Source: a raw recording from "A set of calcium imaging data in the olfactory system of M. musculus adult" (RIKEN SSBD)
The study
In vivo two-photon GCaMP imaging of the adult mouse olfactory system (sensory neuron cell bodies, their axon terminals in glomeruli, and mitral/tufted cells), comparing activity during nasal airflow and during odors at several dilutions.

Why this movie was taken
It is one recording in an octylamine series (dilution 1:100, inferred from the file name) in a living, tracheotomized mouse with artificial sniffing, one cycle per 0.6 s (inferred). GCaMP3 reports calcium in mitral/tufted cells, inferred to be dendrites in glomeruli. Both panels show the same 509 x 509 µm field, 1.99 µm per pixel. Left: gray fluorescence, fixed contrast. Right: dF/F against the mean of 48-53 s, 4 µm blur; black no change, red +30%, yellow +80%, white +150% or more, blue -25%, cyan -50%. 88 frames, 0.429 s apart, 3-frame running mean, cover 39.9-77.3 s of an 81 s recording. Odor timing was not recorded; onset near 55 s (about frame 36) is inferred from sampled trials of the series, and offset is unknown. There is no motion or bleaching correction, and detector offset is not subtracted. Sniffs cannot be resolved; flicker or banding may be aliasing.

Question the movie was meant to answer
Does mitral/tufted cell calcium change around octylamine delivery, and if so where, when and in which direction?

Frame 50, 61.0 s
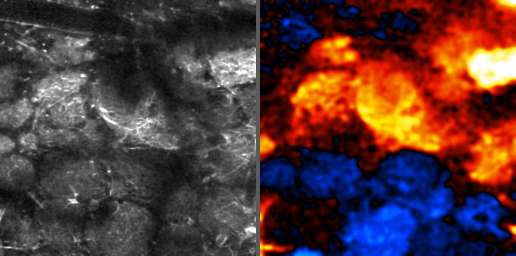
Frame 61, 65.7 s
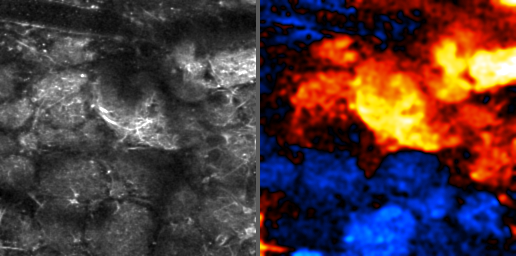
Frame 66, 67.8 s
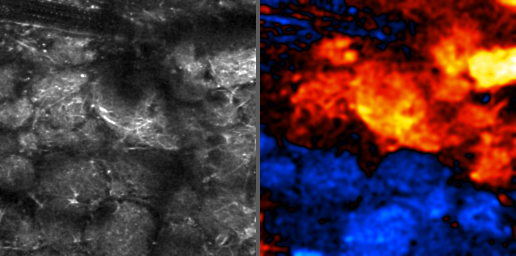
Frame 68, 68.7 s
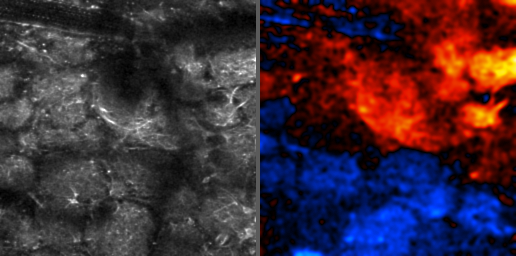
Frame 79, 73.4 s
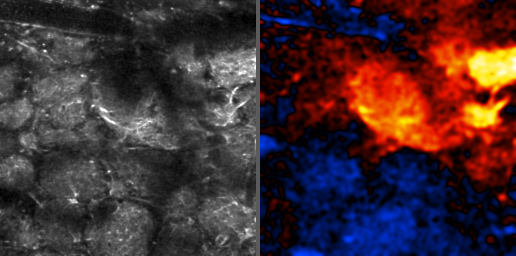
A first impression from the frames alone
One glomerulus accelerates upward while nearly every other excited glomerulus collapses. Seen: it rises slowly from about 61 s, holds at 35-40% at 67.8 s, then climbs to about 60% at 68.7 s and about 90% by 72.6 s, while early and late responders drop sharply between 67.4 and 69 s. Its branched process brightens with it, so the signal follows a resolved structure and is not diffuse glow. Established: odor offset can leave rebound or disinhibited activity in mitral/tufted cells. Inference: the rise began before the drop, so this looks like a slow odor response released from inhibition, or lingering odor acting on a high-affinity input, and not a pure off-response. The opposite trend so close to falling neighbors argues against global optical causes.

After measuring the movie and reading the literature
A glomerulus brightens most after neighbors dim
In one mouse, one small cluster of smell-relay nerve endings became most active just after most of its strongly excited neighbors suddenly dimmed, probably because the odor ended, and it did so in both trials examined.

What could not be tested comes first: there is no valve record, concentration trace, varied pulse or sensory-terminal imaging. The cause is therefore inferred, as is the idea that the odor ends at about 67.4 s.

Mitral and tufted cells relay odor signals from glomeruli to the brain. In this octylamine trial, 24 of 40 excited regions dim at that time in both trials, while one small glomerulus near the right edge surges. It is the only one of 59 regions whose largest response comes after the step. It goes from about +0.5 to +0.6 before the step to +1.0 by 70 s and +1.3 at 72.5 s, with baseline SD 0.03 and a sixfold steeper slope. Its branches brighten too, while the surrounding ring stays low. Shifts across the step are under 0.2 px. A second trial of the same field repeats the curve, and the step maps correlate at 0.96. The 3-frame averaging blurs timing to about 1.3 s but cannot produce a 5 s rise against falling neighbors.

The first account needs narrowing. The glomerulus is not simply late: it peaks at 56 s, drops near +0.1 by 60 s, and recovers partly before the step. In the main movie that early peak cannot be separated from its surroundings; in the other trial it partly can. A left-edge region has a weaker peak-trough-second rise, making 2 of 59. The collapse is partial, and 11 of the 24 falling excited regions rebound.

Release from suppression as the drive falls is the best account, at about 50%. It is not general: only 4 of 12 suppressed regions recover in both trials and none overshoots. I had favored lingering odor acting on a sensitive input. A new test went against it: 8 of 13 early-peaking regions are near baseline after the step, and the post-step map resembles the plateau (r = 0.91), not the onset (r = 0.30). Adaptation might explain that, but I lower it to about 25%. Relief of sensory neurons from block or inhibition is also possible. The rise before the step needs adaptation in any account.

Nearest in print are duration-tracking OFF responses in juxtaglomerular cells (PMC3578271), occasional mitral off-responses (PMC4219419) and glomeruli that respond less at high concentration (PMC11908152). What remains new is one glomerulus with this time course, in two trials of one mouse. The source paper could not be read and may plot it. Varying pulse length and dilution with a photoionization trace would decide.

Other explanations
1. Non-monotonic tuning with lingering odor on a high-affinity input (about 25%; lowered from 50%). For: peaks on both flanks; the strongest responder stays above +70%; long residual activity. Against, from a test run for this revision: 8 of 13 early-peaking regions, expected to be sensitive, are below +0.15 after the step in both trials, and the post-step map resembles the plateau (r = 0.91), not the onset (r = 0.30). Adaptation of the early responders could rescue it, but this is untested.

2. Sensory-neuron effect, meaning receptor inhibition or depolarization block relieved on washout (about 20%). For: predicts the same shape; PMC8059884 finds mitral/tufted suppression usually mirrors glutamate input. Against: nothing measured; untested.

3. A slow response timed from onset (about 4%). For: duration was not varied. Against: the slope changes as the neighbors fall, in 2 of 2 trials.

4. Imaging artefact: drift, glow, saturation, averaging or display (about 1%). Against: checks.

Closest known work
Nearest, PMC3578271 (opened, passages): juxtaglomerular cells with OFF calcium responses whose latency follows odor duration. Same: a rise at odor end near glomeruli in living mouse. Differs: cell bodies; duration was tested there and not here.

PMC4219419 (opened, passages): mitral cells occasionally show off-responses; none in almost 1000 external-tufted cell-odor pairs. Differs: somata.

PMC11908152 (opened, passages): 39% of categorized mitral/tufted glomeruli increase then decrease with concentration. Same: cell class and compartment. Differs: amplitude during odor; no post-odor surge in passages read.

PMC6397952 (opened, passages): mitral/tufted units selective for concentration decrements. Differs: spikes, sniff-scale steps.

PMC8059884 (opened, passages): diverse glutamate drive to mitral/tufted dendrites. Differs: no matching surge in passages read.

PMC3610170 (opened, passages): sniff bursts can mimic offset responses in awake mice; here sniffing is said (inferred) to be artificial.

Left as new: one example of a peak-trough-larger late peak in a whole mitral/tufted glomerulus.

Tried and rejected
- Glow from neighbors: rejected for the post-step surge (ring flat); not fully excluded for the onset peak in the main movie.
- Drift or focus: rejected; at most 0.18 px across the step. A 0.3 px shift near the top vessel builds up before the step.
- Averaging: the 3-frame mean spreads an instant change over three frames, about 1.3 s. It cannot make a 5 s rise opposite in sign to neighbors, but it blurs the sub-second order of events.
- Excerpt: frames stop at 77.3 s of an 81 s recording, so the return to baseline is not seen.
- Chance in one trial: rejected; 2 of 2.
- Lingering odor as leading explanation: demoted after the map and early-responder tests.
- 'General disinhibition': not supported; 4 of 12 suppressed regions recover.

